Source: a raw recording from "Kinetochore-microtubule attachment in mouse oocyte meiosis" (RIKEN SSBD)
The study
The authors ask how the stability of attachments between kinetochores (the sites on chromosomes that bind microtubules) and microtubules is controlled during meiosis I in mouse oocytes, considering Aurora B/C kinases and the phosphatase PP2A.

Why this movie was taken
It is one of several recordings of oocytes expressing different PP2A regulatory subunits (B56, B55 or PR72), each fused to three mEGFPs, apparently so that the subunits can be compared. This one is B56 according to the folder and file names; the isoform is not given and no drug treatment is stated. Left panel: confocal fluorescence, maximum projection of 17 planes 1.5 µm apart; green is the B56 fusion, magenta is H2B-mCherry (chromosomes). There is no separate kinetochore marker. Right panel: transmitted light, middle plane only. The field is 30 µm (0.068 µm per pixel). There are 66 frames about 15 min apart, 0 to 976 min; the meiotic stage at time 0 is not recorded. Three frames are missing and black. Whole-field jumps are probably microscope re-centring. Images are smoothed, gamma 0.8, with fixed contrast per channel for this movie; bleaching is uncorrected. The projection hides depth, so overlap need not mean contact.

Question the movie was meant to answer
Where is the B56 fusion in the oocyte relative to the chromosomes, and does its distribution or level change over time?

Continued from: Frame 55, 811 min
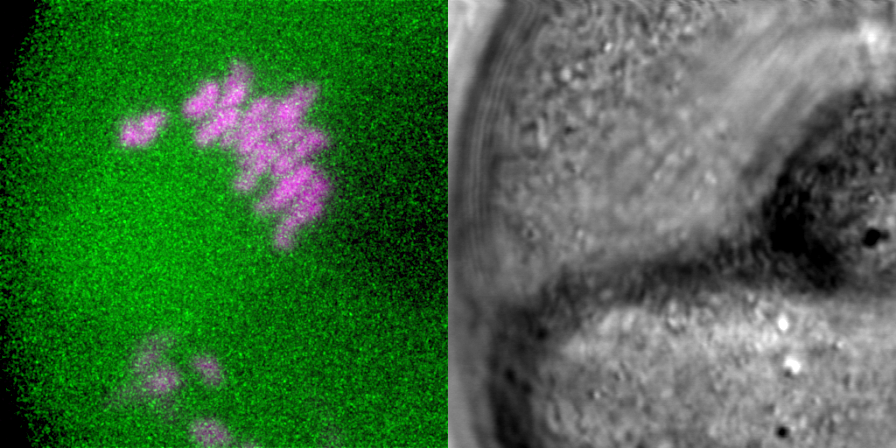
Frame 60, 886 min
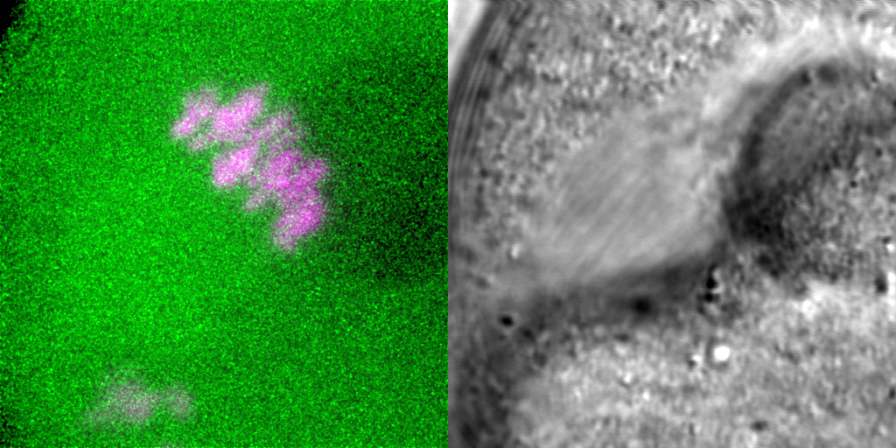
The oocyte has recovered its displaced chromosome while staying in metaphase II. The chromosome is still well off the plate at 826 min, reaches its corner by 841 min, stands slightly apart again at 871 min and lies within the plate's edge at 886 min. Another swings out from the opposite end from 826 to 856 min and is drawn back. These reversible excursions fit kinetochores losing, correcting or rebalancing attachments, probably with continuing error correction, so the insecure grip at 811 min was temporary. Tilt may exaggerate the distances.

The probable spindle now shows as a smooth, finely striated zone beside the cleft, with fibres parallel to the chromosomes' long axes, strengthening the bipolar reading. The dark body next to it keeps the droplet's curved rim and very weak B56, so it is the same inclusion lying partly under granular cytoplasm, close against the spindle.

Diffuse B56 looks dim through 856 min and bright at 886 min, but both follow the illumination; the underlying level changes little. No B56 spots accompany the chromosome's return, so any kinetochore pool remains undetected.

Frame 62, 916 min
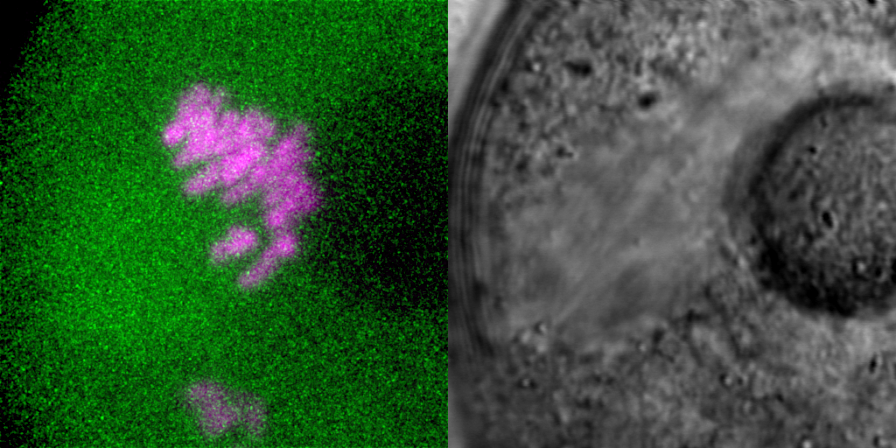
The oocyte remains in metaphase II while chromosomes at one end of its plate again lose their alignment. By 901 min one hangs from the plate's lower corner; by 916 min an isolated chromosome and an elongated neighbour lie several micrometres toward the same presumed pole, and the rest stay in a broader plate. Continuing error correction could cause this, but tilt probably contributes, since the cleft steepens and then slips from the imaged plane. Striations persist along the chromosomes' long axes, so the probable bipolar spindle survives. The polar body's chromatin also remains separate.

The dark body now shows a nearly complete round, sharply rimmed outline about 15 µm across, the size of the droplet seen after anaphase I, with very weak B56 over it. This confirms an oil-like inclusion rather than a cell lobe, which should contain diffuse B56.

B56 dims at 916 min in step with the transmitted light, so this is not a loss of protein; H2B does not dim with it. B56 still forms no spots on aligned or displaced chromosomes.

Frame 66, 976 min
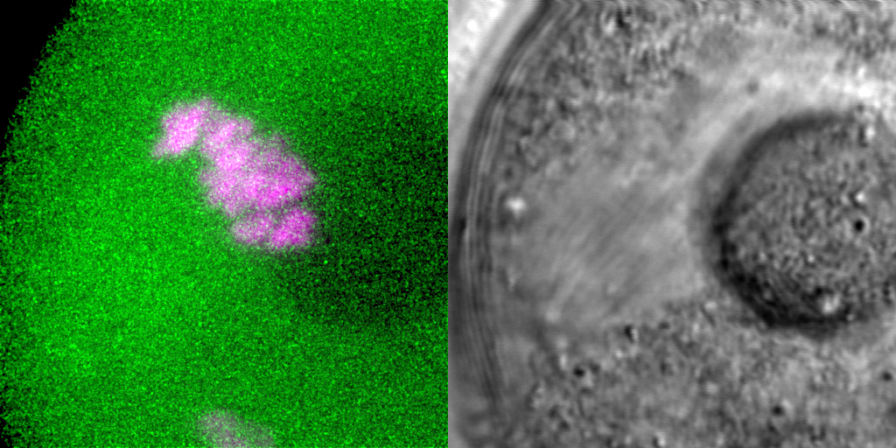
The oocyte ends the movie still arrested in metaphase II, after drawing its stray chromosomes back into a compact plate. At 931 min chromosomes stand off both ends of the set. By 961 min it opens into two clusters, but the gap lies along the spindle fibres and divides the plate lengthwise, whereas anaphase would separate the sisters along those fibres. By 976 min they form one band, about 13 by 5 µm, with one chromosome slightly apart. Continued rebalancing of kinetochore pulls fits this, though tilt may have exaggerated both the opening and the closing. Striations still run across the plate, so the probable spindle survives.

Diffuse B56 is bright at 961 and 976 min, including over the spindle zone toward the cell edge. Allowing for illumination, it now stands roughly threefold above its level at 601 min, a rise that has held through metaphase II. H2B on the plate has about doubled in the same time, so movement toward better imaging depth may account for part of it. B56 therefore entered the chromosome region after nuclear breakdown but never visibly concentrated at kinetochores. The bright, diffuse pool in the depth projection could hide a small bound fraction, so its absence is not shown.

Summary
Meiosis I separates homologous chromosomes: nuclear breakdown releases them, spindle microtubules bind their kinetochores, and attachments are corrected until homologs part. Aurora B/C is known to loosen these attachments, while PP2A-B56 helps stabilise them.

This oocyte begins with its nucleus intact, excluding the B56 fusion at 0 and 15 min. The envelope is gone by 30 min, and condensed bivalents spread over about 20 µm by 105 min. They form an elongated group by 225 min and loosen repeatedly through 360 min. Anaphase I occurs between 390 and 405 min. One set stays in view and re-expands from 480 min, beside a dark cleft that bounds a forming compartment; at 511 min chromatin scatters across the field, with both sets probably overlapping in projection. By 601 min one set forms a meiosis II plate across a probable spindle, while the other stays disordered beyond the cleft, probably in a large polar body. The plate repeatedly loses and regains individual chromosomes, but sisters do not separate by 976 min, consistent with metaphase II arrest.

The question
The movie answers partly. B56 is cytoplasmic and largely excluded from the nucleus at 0 min, then diffuse around chromosomes after breakdown (105 and 360 min). It never forms recognisable kinetochore spots, even on the spread-out plate at 601 or 781 min. Another B56 oocyte of the series does show many such spots in meiosis I and II, so the pattern can be seen with this method; a different isoform or expression level could explain the contrast. Its one clear concentration here is a single structure, seen from 450 to 721 min and not a kinetochore pattern. The short swings in diffuse B56 follow the transmitted light and are shared with a neighbouring oocyte, so they reflect illumination, and the level shows no clear trend until about 600 min. It then rises roughly threefold by 976 min without reversing. H2B on the plate about doubles in that time, so part of the rise is probably depth, and accumulation is not proved. With no kinetochore marker and a bright diffuse pool in the projection, a small bound fraction could be missed; endogenous B56 might also behave differently.

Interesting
1. B56 forms one curved structure after anaphase I (crescent at 480 and 526 min) that settles at the cleft, later moves with polar-body chromatin, and is not seen from 736 min. Two other B56 oocytes form a similar bar in the cleft beside the polar body, whereas none was seen in a B55 oocyte. A midbody or spindle remnant is therefore likely, and I am moderately confident. Tubulin and membrane markers, and mEGFP alone, would test it.

2. Anaphase I begins about 6 h after nuclear breakdown from a loose group (390 to 405 min). Three other B56 oocytes divide after about 5-6 h, against about 7-8 h in two B55 oocytes. Excess B56 might stabilise attachments early, but six cells at unknown expression levels cannot show this, and my confidence is low. Comparing uninjected, mEGFP-only and B56-dose series with labelled spindles would test it.

3. Metaphase II chromosomes leave and rejoin the plate (721, 811 to 886, and 916 to 976 min). Kinetochores probably keep correcting or rebalancing attachments during arrest; I am moderately sure, since tilt may exaggerate distances. Faster three-dimensional imaging with kinetochore and tubulin markers, with and without Aurora B/C inhibition, could test it.

